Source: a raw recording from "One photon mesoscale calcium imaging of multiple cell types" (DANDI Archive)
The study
The collection holds dual-wavelength widefield recordings of mouse dorsal cortex with GCaMP6 in one class of neuron: excitatory neurons (awake or anaesthetised), or PV, SOM or VIP inhibitory interneurons (awake). It was made so that cortex-wide activity can be compared across brain states and cell types.

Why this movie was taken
It is one recording of many, from awake mouse PV03, with GCaMP6 in parvalbumin (PV) interneurons; no stimulus or behaviour is recorded. Both hemispheres are seen from above, front at the top. Left: fluorescence at 470 nm excitation, vessels dark. Right: 470 nm dF/F minus 395 nm dF/F (reference, to reduce blood-volume signals), each against the pixel's median in this clip; brighter means more calcium, black -8.2%, white +25.2%. Signals are pooled; single cells are not resolved. Excerpt of 0 to 59.7 s: 200 frames, each averaging 3 raw frames taken at 10 Hz (about 0.3 s per frame), with 1.5 px smoothing on the right and no motion or bleaching correction. Vessel-shaped changes and flicker outside the brain are residual blood or movement signals. Scale not reliably recorded; the picture may be mirrored.

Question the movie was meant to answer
How does the pooled calcium activity of PV interneurons vary over the dorsal cortex and over time in an awake mouse?

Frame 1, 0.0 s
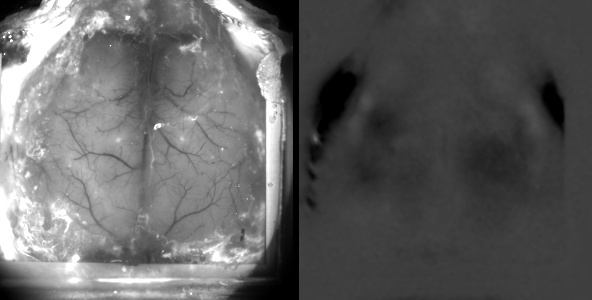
The dorsal cortex of both hemispheres lies in view here, divided at the midline by the sagittal sinus and fed by branching surface vessels, with GCaMP6 carried by its parvalbumin (PV) interneurons. From other work, PV cells are mostly fast-spiking basket and chandelier cells that release GABA onto the somata, proximal dendrites and axon initial segments of pyramidal neurons. They are driven by thalamic and local excitatory input, so their firing usually rises with that of their excitatory neighbours and keeps it brief and in check. Spikes open calcium channels, and GCaMP6 reports the calcium over tenths of a second, pooled across many somata and neurites. With no stimulus recorded, the movie asks how this inhibition varies spontaneously, and whether areas and hemispheres vary together.

At the start the PV population is quiet: most of the cortex sits near its clip median, and the corrected signal is slightly below it in broad patches of both hemispheres, probably in or near somatosensory cortex. The uncorrected fluorescence of these patches sits about 0.4 to 3% above its own median, so the deficit comes mainly from the blood-volume correction and is not evidence of silenced interneurons. The strong dark shapes at the lateral margins lie outside the exposed cortex, in flanking tissue that is dimmer now than over most of the clip, so they say nothing about interneurons.

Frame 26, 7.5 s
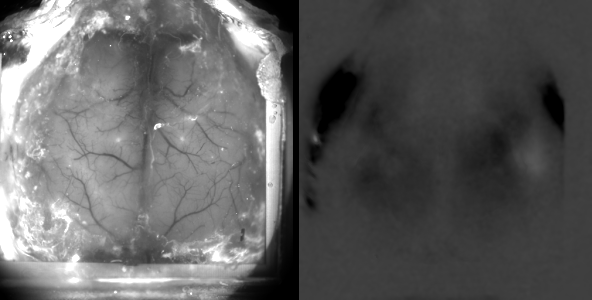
The PV interneurons work in brief bouts lasting a second or two, engaging matching areas of both hemispheres. Anterolateral cortex rises briefly at 0.3 s, then parietal and posterior somatosensory cortex dips in both hemispheres around 1.2 s. Matching lateral patches, perhaps barrel cortex, rise by 1.8 s, and by 3.0 s a weak wave lifts parietal, posterior and medial frontal cortex above the median before the central region falls below it again by 3.6 s. By 5.1 s a stronger, nearly mirror-image rise of about 9 to 10% fills anterolateral cortex, probably orofacial and forelimb sensorimotor areas, while the parietal region dips again; the rise fades by about 6.9 s.

Such a pattern could accompany a facial or forelimb movement, with thalamic and local excitatory input recruiting PV inhibition there, but behaviour was not recorded. The flanking tissue stays steadily low, so its light does not create the rise. The central dips may reflect withdrawn excitatory drive, although the blood-volume correction accounts for much of their depth; the first dip outlasts its anterolateral rise, so the two are not rigidly coupled.

By 7.2 s a lateral patch has risen by about 6%, mainly in one hemisphere, showing that coupling is incomplete.

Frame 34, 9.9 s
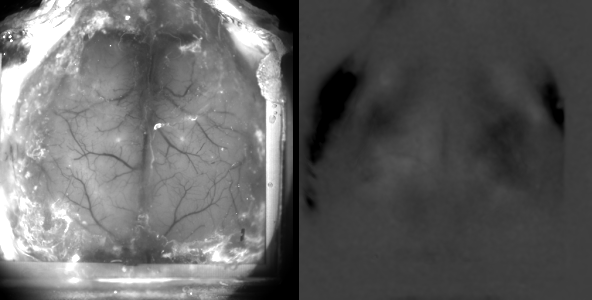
PV interneurons spend this interval in an uneven state: the corrected signal stays low for about two seconds in central somatosensory and adjoining parietal cortex of both hemispheres, while more lateral cortex stays slightly raised. The dip is clear by 7.8 s and deeper in the hemisphere with the lateral patch. That patch persists to about 9.6 s, and the opposite lateral cortex joins it most clearly at 9.0 s, when anterolateral cortex also rises by about 3% on both sides, so lateral recruitment is bilateral but unequal in timing and strength. Weak medial frontal rises last from about 8.1 to 9.3 s.

The dip then retreats from behind: small patches rise along its posterior edge in both hemispheres at 9.6 s, and by 9.9 s one parietal area is above baseline while its counterpart remains low. Excitatory drive has probably shifted between areas, perhaps with local inhibition of PV cells as well. The uncorrected fluorescence is close to its median here, so the slow blood-volume correction supplies most of the dip's depth, but it explains the focal, asymmetric recovery less easily.

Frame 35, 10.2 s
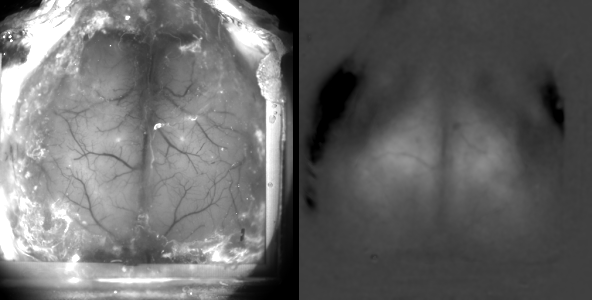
PV interneurons across medial parietal and adjoining posterior somatosensory cortex are recruited together in both hemispheres, turning the preceding low state into a strong bout within about 0.3 s. Their pooled calcium reaches roughly 10% above the clip median, while anterolateral cortex stays near or slightly below it. The rise is strongest in the parietal area that was already above baseline at 9.9 s, so that small patch was probably the start of this event, with its counterpart joining by the next frame.

Such speed and near-symmetry suggest a shared excitatory volley, from thalamus or through callosal and long-range cortical connections, that drives PV cells along with pyramidal neurons and recruits perisomatic inhibition. Blood volume usually changes more slowly, and the sinus and surface veins stay darker than the tissue around them, as expected if the signal comes from labelled neurons. The earlier anterolateral bout left this region low, so different networks take turns.

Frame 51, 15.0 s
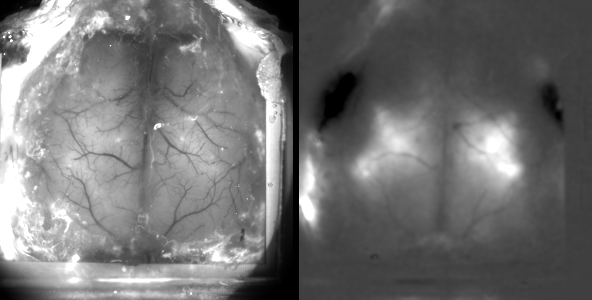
PV interneurons in both hemispheres now hold a sustained bout. The broad parietal rise at 10.2 s sharpens by 11.1 s into strong activity in what are probably the limb and trunk somatosensory areas, with a second focus behind and lateral to it, perhaps posterior barrel cortex. Calcium reaches the top of the range, about 25%, in one hemisphere and about 20% in the other. A medial frontal strip rises with them by up to about 8%, while lateral frontal and anterolateral cortex stays near or below the median.

The bout weakens by 13.5 s, strengthens again at 14.1 s and persists at 15.0 s. GCaMP6 usually decays within about a second, so renewed excitatory drive probably maintains it, and not every bout lasts only the second or two described earlier. The posterior focus emerges earlier in one hemisphere, so local input adds to shared drive.

Body movement could supply that drive: in other work, the limb somatosensory areas best distinguish running from rest (PMC10986998). At 15.0 s the tissue flanking one hemisphere brightens sharply in the uncorrected fluorescence while the cortex stays in place, so non-cortical tissue, perhaps muscle, also becomes active. Posterior vessels stand out more, as expected of unlabelled vessels against active tissue.

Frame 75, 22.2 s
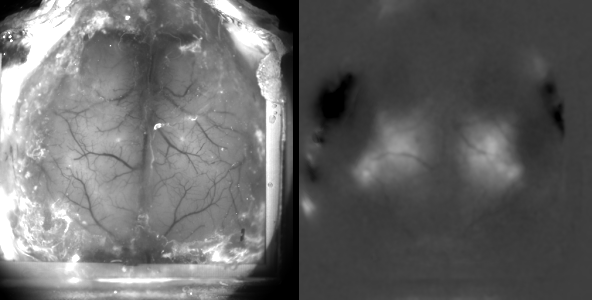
PV interneurons in the limb and trunk somatosensory areas and in the focus behind them stay engaged in both hemispheres, so this bout has now lasted about 12 s, though it is weakening. It ebbs by about 17.1 to 17.4 s, most clearly in the posterolateral foci, and strengthens to a new peak at 18.3 s, when calcium also rises across medial frontal cortex and posterior cortex, probably including visual areas. Those rises then fade, and by 22.2 s the core regions and posterolateral foci dominate, while lateral frontal and anterolateral cortex stays near or below the median.

The core holds its place as its strength varies, so renewed excitatory drive probably keeps reaching the same network, perhaps during continuing movement or arousal, and recruits posterior areas only when strong. The tissue flanking one hemisphere flares strongly around 16.5 s, just before cortical activity ebbs, and is fading when the network peaks, so its light does not produce the bout. The sinus and posterior vessels lose contrast as the surrounding tissue falls, which again fits unlabelled vessels against active neuropil better than blood-volume change.

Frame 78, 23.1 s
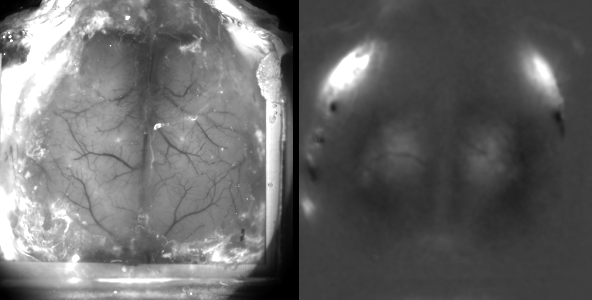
PV interneurons in the limb and trunk somatosensory areas are losing their drive together in both hemispheres, and the roughly 13 s bout is ending. Calcium falls at each step over 0.9 s, a rate compatible with GCaMP6 decay once firing drops. The posterolateral foci almost disappear, leaving two weak central cores, while the surrounding lateral and posterior cortex dips below the median, probably because excitatory input is withdrawn over a wider area.

A near-mirror-image flare then appears at both anterolateral margins, faint by 22.8 s and very strong at 23.1 s. It lies at or beyond the edge of exposed cortex, so it is probably not cortical PV activity. The 470 nm fluorescence rises by about 10% in one margin while the 395 nm reference barely changes, which points to a calcium signal in labelled tissue more than to displacement. Jaw muscle is a guess: rodent fast-twitch fibres express parvalbumin strongly (PMC3441610), so a PV-driven line could label temporalis. Slow brightening of the margins began around 22 s, together with the cortical decline, but the flare itself came later, so its light does not explain the decline; one change in behaviour could underlie both.

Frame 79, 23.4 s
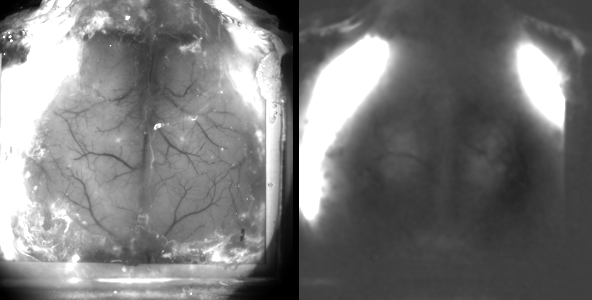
The tissue flanking the cortex, rather than the PV interneurons, produces the main event here: both anterolateral flares grow within 0.3 s to exceed the top of the range, and one reaches far back along the lateral margin. The same tissue brightens strongly in the uncorrected fluorescence, so subtraction of the reference did not create the flare. Cortical vessels and the fixed frame keep their positions, the frame does not brighten, and the reference stays nearly flat where the margin can still be read, which argues against displacement or stray room light. The guess of labelled temporalis therefore gains weight: calcium released in fast-twitch fibres as both jaw muscles contract, perhaps in a bite or chewing stroke, would look like this, though no jaw movement is recorded.

Scattered light from the flare probably causes the glow over adjoining lateral cortex, so that should not be read as PV recruitment; in other work a deep source can spread over 3 to 4 mm of brain surface (PMC7647397). The limb and trunk cores fade slightly further, with low lateral cortex around them, so the bout's decline continues without a clear cortical response.

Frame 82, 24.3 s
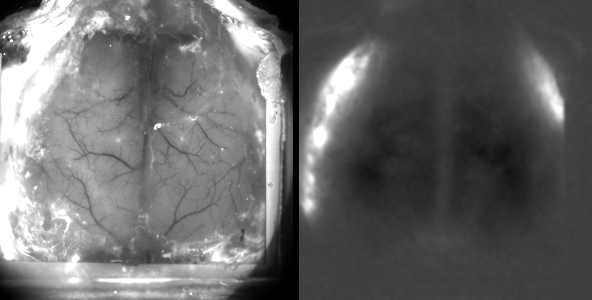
The PV interneurons lose the last of the long bout and drop into a low state in both hemispheres. The limb and trunk cores sink step by step from 23.4 s and barely stand out by 24.3 s, while the somatosensory and parietal cortex around them falls clearly below the median, most deeply in two roughly matching lateral patches. The sagittal sinus now looks lighter than the tissue beside it, the reverse of the bout, as expected if labelled neuropil dims around an unlabelled vessel. The uncorrected fluorescence falls as far, so the blood-volume correction does not create this low, and withdrawn excitatory drive probably explains it. Loss of scattered flare light could deepen the lateral fall but hardly the central one.

The flanking tissue fades on both sides together; the flare on one side loses about three-quarters of its height in 0.9 s, much like GCaMP6 decay after a brief calcium release, which fits a jaw-muscle contraction ending, while the other side is still partly above the top of the range. There the flare breaks into separate bright patches, possibly unevenly labelled or recruited fibre bundles.

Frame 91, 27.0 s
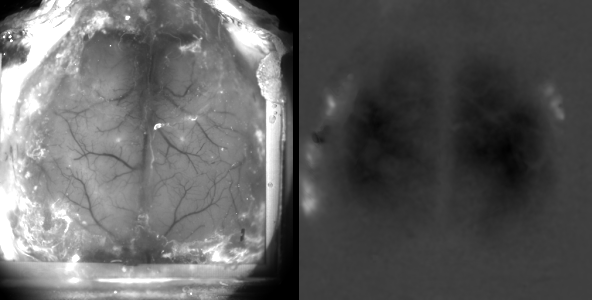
The PV interneurons settle into a deeper low state across both hemispheres after one brief partial recovery. By 25.2 s calcium returns close to the median in medial parietal and somatosensory cortex while matching lateral strips stay low, so a weak excitatory volley probably reached only the former bout network. It falls again by 25.8 s, and by 27.0 s the depression covers most somatosensory cortex, extends into frontal motor areas and is deepest laterally. Shared withdrawal of excitatory drive probably explains this, perhaps as the animal becomes still or less aroused. The uncorrected fluorescence falls as deeply, so the blood-volume correction does not create it. The sinus blends with its surroundings at 25.2 s and looks lighter again afterwards, supporting dimming of labelled tissue around it.

The flanking tissue fades without following the cortical recovery and relapse, so scattered light does not set this sequence. Most of its flare is gone by about 25.8 s, but it settles roughly 8 to 12% above its level before the flare, with bright patches persisting at 27.0 s. If it is muscle, low sustained activity may have replaced the brief contraction.

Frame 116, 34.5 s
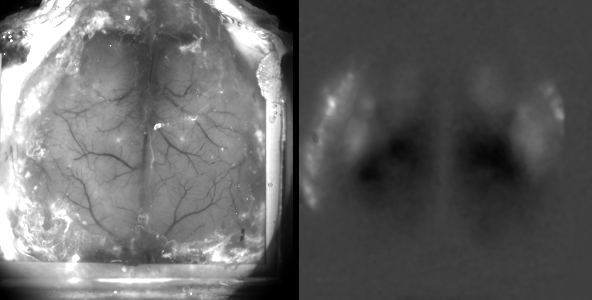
The PV interneurons shift from a widespread low state to a split one: anterolateral and frontal cortex become active while the former bout network stays suppressed. The central somatosensory low deepens by 28.2 s. Anterolateral cortex then rises by 3 to 5% at 28.8 s, and at 29.1 s central and parietal cortex lifts briefly just above the median in both hemispheres while the posterolateral foci stay below it; the lift is falling by 29.4 s, and the low is deep again by 32.1 s. This second brief recovery suggests that excitatory volleys still reach the network without sustaining it.

By 33.3 s matching lateral patches appear, with fainter frontal motor ones. They reach about 5 to 6% in anterolateral cortex by 33.9 s and extend backward by 34.5 s, probably as orofacial sensorimotor circuits recruit PV inhibition, perhaps during whisking or licking. The central low narrows from the front and sides but persists, so drive is redistributed rather than restored everywhere.

The flanking tissue brightens too, mostly on one side, but gradually from about 27 to 32 s and then levels off before the patches appear. Its scattered light therefore does not time them, and they lie well inside exposed cortex.

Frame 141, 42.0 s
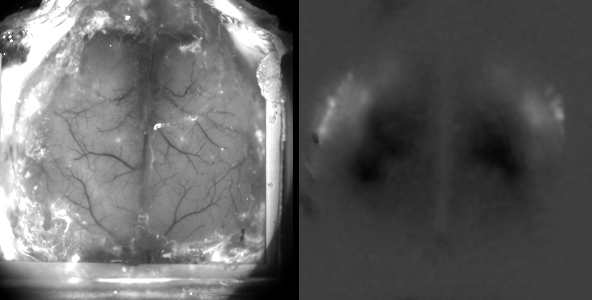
The PV interneurons keep the split state for most of this interval: anterolateral cortex is recruited in repeated brief waves while central somatosensory cortex stays low, with one release that spares its core. The frontal rise is gone by 35.7 s, but anterolateral cortex stays raised and peaks again near 37.2 s, at about 5 to 7% in the two hemispheres, and near 39.9 s, at about 5%. Orofacial circuits are probably re-engaged each time. The low varies in depth, easing at 38.4 s and deepening again at 39.6 s, unequally in the two hemispheres, as if local circuits adjust a shared loss of drive.

By 40.8 s anterolateral cortex has fallen to or below the median, calcium returns near it over most parietal and posterior cortex and rises slightly in medial frontal cortex, yet the probable limb and trunk cores remain low. Excitatory drive has probably reached the surrounding network but largely bypassed these cores, unlike at 29.1 s. By 42.0 s the low is broad again and deepest laterally. This rapid reversal argues against bleaching or slow blood-volume change as the main cause.

Anterolateral cortex brightens again in both hemispheres at 42.0 s. The flanking tissue is fading meanwhile, so its light does not cause these waves.

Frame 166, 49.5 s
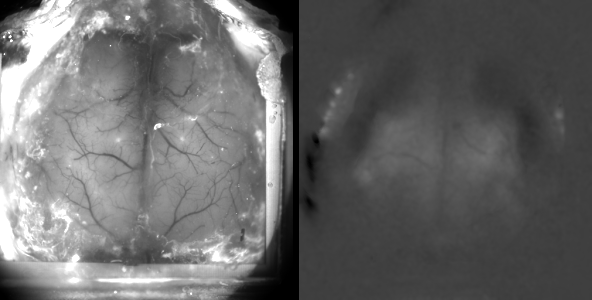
The PV interneurons of central somatosensory and parietal cortex switch from suppressed to active, ending a low state that had returned repeatedly since about 24 s. First, by 43.2 s, anterolateral and frontal cortex peaks in both hemispheres while the central low persists; its patches have distinct edges inside exposed cortex, so local PV recruitment probably produces them. That bout largely fades by 44.4 s, leaving lateral remnants. The central low eases sharply but briefly at 46.8 s, more in one hemisphere than the other, then deepens again by 48.3 s.

By 49.2 s the central network has risen above the median in both hemispheres, climbing by about 10% within 0.6 s, while anterolateral cortex stays slightly below it. A shared excitatory volley, perhaps with movement or arousal, probably re-engaged the former bout network, though this first step is weaker than the one at 10.2 s. The sinus and veins now look darker than the tissue, as expected when labelled neuropil brightens around them. The flanking bright spots barely change across the switch, so their scattered light does not cause it.

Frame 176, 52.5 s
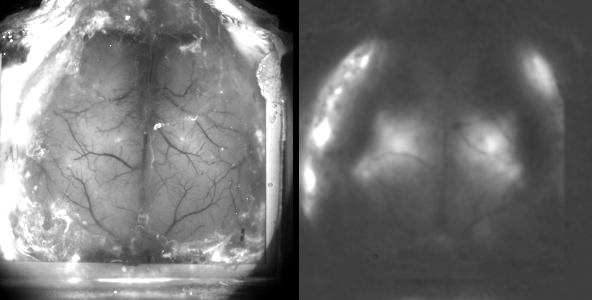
PV interneurons of the limb and trunk somatosensory areas have re-entered a full, sustained bout, of which the weak rise at 49.5 s was the onset. Calcium climbs steeply by 50.1 s in both hemispheres and stays high for over 2 s. Cores and posterolateral foci, perhaps barrel cortex, rise together, but the balance then differs: one focus exceeds its core from 50.4 to 51.3 s, and the other sharpens by 51.3 s. Activity then shifts toward the central cores, which reach about 19% by 52.5 s as the foci soften. The layout closely matches the first long bout, so repeated excitatory drive probably recruits the same connected network, with local circuits setting the balance within it. A small posterior patch, possibly visual cortex, joins mainly in one hemisphere around 51.6 s.

By 52.5 s both flanking tissues flare, perhaps another jaw-muscle contraction. This flare arrives mid-bout, whereas the one at 23 s came as a bout ended, so it does not simply mark termination. The darker lateral cortex between flare and cores shows that scattered light does not produce the cores.

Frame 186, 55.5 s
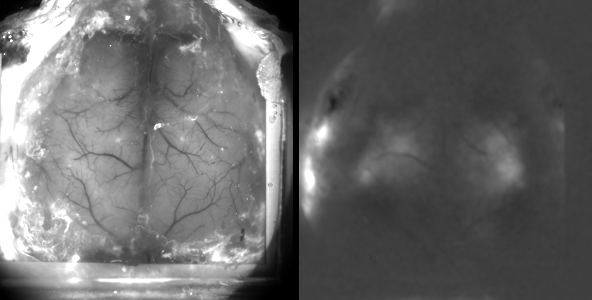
PV interneurons of the limb and trunk areas hold their bout until about 54.6 s, then lose drive in both hemispheres, with calcium falling most between 54.9 and 55.5 s. Withdrawn excitatory input and GCaMP6 decay probably set this pace, weakening a bout that had lasted about 6 s. The cores lose their lead: by 55.5 s the posterolateral foci are slightly stronger than the cores in both hemispheres, most clearly in one, so local circuits do not disengage evenly. Posterior cortex dips slightly below the median.

The flanking flare peaks at 52.8 s and fades by 53.4 s without ending the bout. A second, strongly one-sided flare lies farther back, peaks at 54.9 s and shrinks to about a third of its area by 55.5 s, perhaps an unequal jaw-muscle contraction. It coincides with the cortical decline, as at 23 s, perhaps through a shared change in behaviour, but the earlier flare shows that this link is not obligatory. The reference signal and tissue position barely change, so the bright and dark patches within the flares more probably reflect fibre bundles active to different degrees than shifting tissue.

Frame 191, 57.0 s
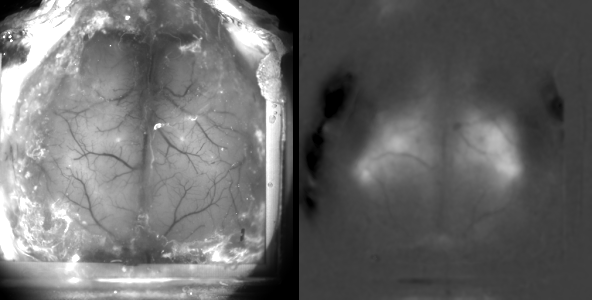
The PV interneurons of the limb and trunk network only paused, then were strongly re-engaged in both hemispheres. Calcium falls until about 56.1 s, leaving weak cores and posterolateral foci, with posterior cortex below the median. By 56.4 s one posterolateral focus strengthens to about 6% while its core and the opposite focus hardly change. Cores and foci then rise steeply together by 56.7 and 57.0 s, and posterior cortex recovers to around the median. That focus may be where thalamic or local excitation first re-recruits PV inhibition here, but it is not a fixed entry point: the cores rose more at 10.2 s, and cores and foci rose together near 50 s.

Anterolateral cortex stays low, so recruitment remains selective. The flanking tissue falls well below the median, perhaps as jaw muscle relaxes; its scattered light therefore cannot explain the cortical rise. The sinus and veins again stand out dark against active, labelled tissue.

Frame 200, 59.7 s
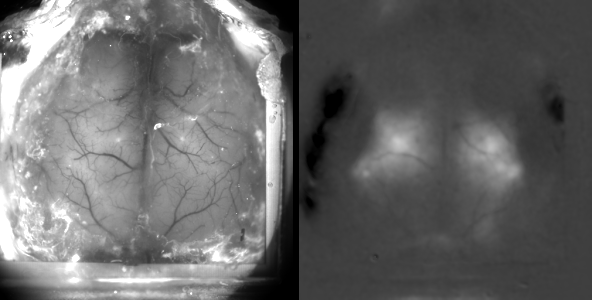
The PV interneurons of the limb and trunk network hold the re-engaged bout in both hemispheres, and it is still running when the clip ends. Calcium ebbs from 57.6 to about 58.5 s, narrowing to the cores and posterolateral foci while posterior cortex dips, then strengthens by 59.4 s, so excitatory drive probably arrives in successive waves. Cores and foci begin to recover together at 58.8 s in both hemispheres, with no focus leading. By 59.7 s one focus softens while its core holds, so the balance within the network still shifts locally.

A small posterior patch, perhaps visual cortex, joins in one hemisphere by 59.4 s, much as at 51.6 s, suggesting that strong bouts can spread along a repeatable, lopsided path. Lateral frontal and anterolateral cortex stays near or below the median, and the flanking tissue stays mostly dark, so this wave needs no jaw-related flare. Over the minute, PV inhibition is thus organised as recurring, largely bilateral networks whose balance shifts within seconds.

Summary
PV interneurons, which restrain pyramidal cells at the soma and axon, were recruited here as large, mostly bilateral networks, probably by shared thalamic and cortical excitation. Early activity was brief: lateral patches rose at 1.8 s, a weak parietal and medial frontal wave passed at 3.0 s, and anterolateral cortex rose by about 10% at 5.1 s. At 10.2 s, medial parietal and posterior somatosensory cortex switched on within about 0.3 s. This became a 13 s bout in the probable limb and trunk areas and posterolateral foci, reaching about 20 to 25% and ending near 23 s. Calcium then fell below the median (24.3 s), deepest near 28 and 32 s, with brief recoveries at 25.2, 29.1, 40.8 and 46.8 s. Anterolateral cortex, at times with frontal cortex, rose in repeated waves (28.8, 33.9, 37.2, 39.9, 43.2 s) while the central region mostly stayed low. The limb and trunk network returned from 49.2 s, weakened by 56.1 s, re-engaged by 57.0 s and was still active at 59.7 s. Tissue flanking the cortex flared separately, possibly from jaw muscle.

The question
The movie answers this partly. Pooled PV calcium varies strongly, in bouts and lows lasting from about one second to over ten, and the two hemispheres vary closely together in the central cores (correlation about 0.98) and slightly less so anterolaterally (about 0.9), though unequally in strength. The most active territory is central somatosensory and parietal cortex with its posterolateral foci (15.0, 59.7 s); the same region shows deep lows (28.2, 32.1 s). Anterolateral waves fall outside the central bouts, but moment to moment the two territories are almost uncorrelated. Areas are inferred from position, and the median baseline shows relative change, not absolute firing. The bouts and the later lows are present in the uncorrected fluorescence, whereas much of the central dip in the first 10 s comes from the blood-volume correction. Without behaviour, the cause of each bout is unknown. One minute from one mouse cannot establish general rules.

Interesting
1. Anterolateral cortex is recruited in brief waves only while the central network is out of its bouts (5.1, 33.9, 37.2, 43.2 s). This could reflect switching between orofacial and body-related drive, but within the quiet periods the two do not alternate beat by beat. In other work, limb somatosensory areas best distinguish running from rest (PMC10986998) and PV cells of visual cortex respond strongly to locomotion (PMC5030095). I am moderately sure of the pattern, not the cause. Longer recordings with face and body video, and excitatory-neuron imaging, would test it; silencing one network would test whether it suppresses the other.

2. Strong bouts reuse one layout, also seen in a second PV mouse of this dataset, but spread unevenly: cores rose more at 10.2 s, cores and foci rose together at 49.2 s, one posterolateral focus led at 56.4 s, and a posterior patch joined mainly one hemisphere at 51.6 and 59.4 s. Local circuits may shape shared drive. Confidence is low to moderate, given few bouts. Faster imaging, sensory mapping and local inactivation would help.

3. Flanking tissue flares on both sides (23.4, 52.8 s), sometimes mainly on one (16.5, 54.9 s). The 395 nm reference barely changes and the tissue does not shift, so calcium in labelled tissue is likelier than movement. Rodent fast-twitch muscle expresses parvalbumin strongly (PMC3441610), so jaw muscle may carry GCaMP6. A second PV mouse shows similar lateral flares; none stood out in one VIP and one excitatory-neuron recording. Confidence is moderate for a calcium signal, low for the muscle's identity. Histology of temporalis and jaw electromyography would test it.

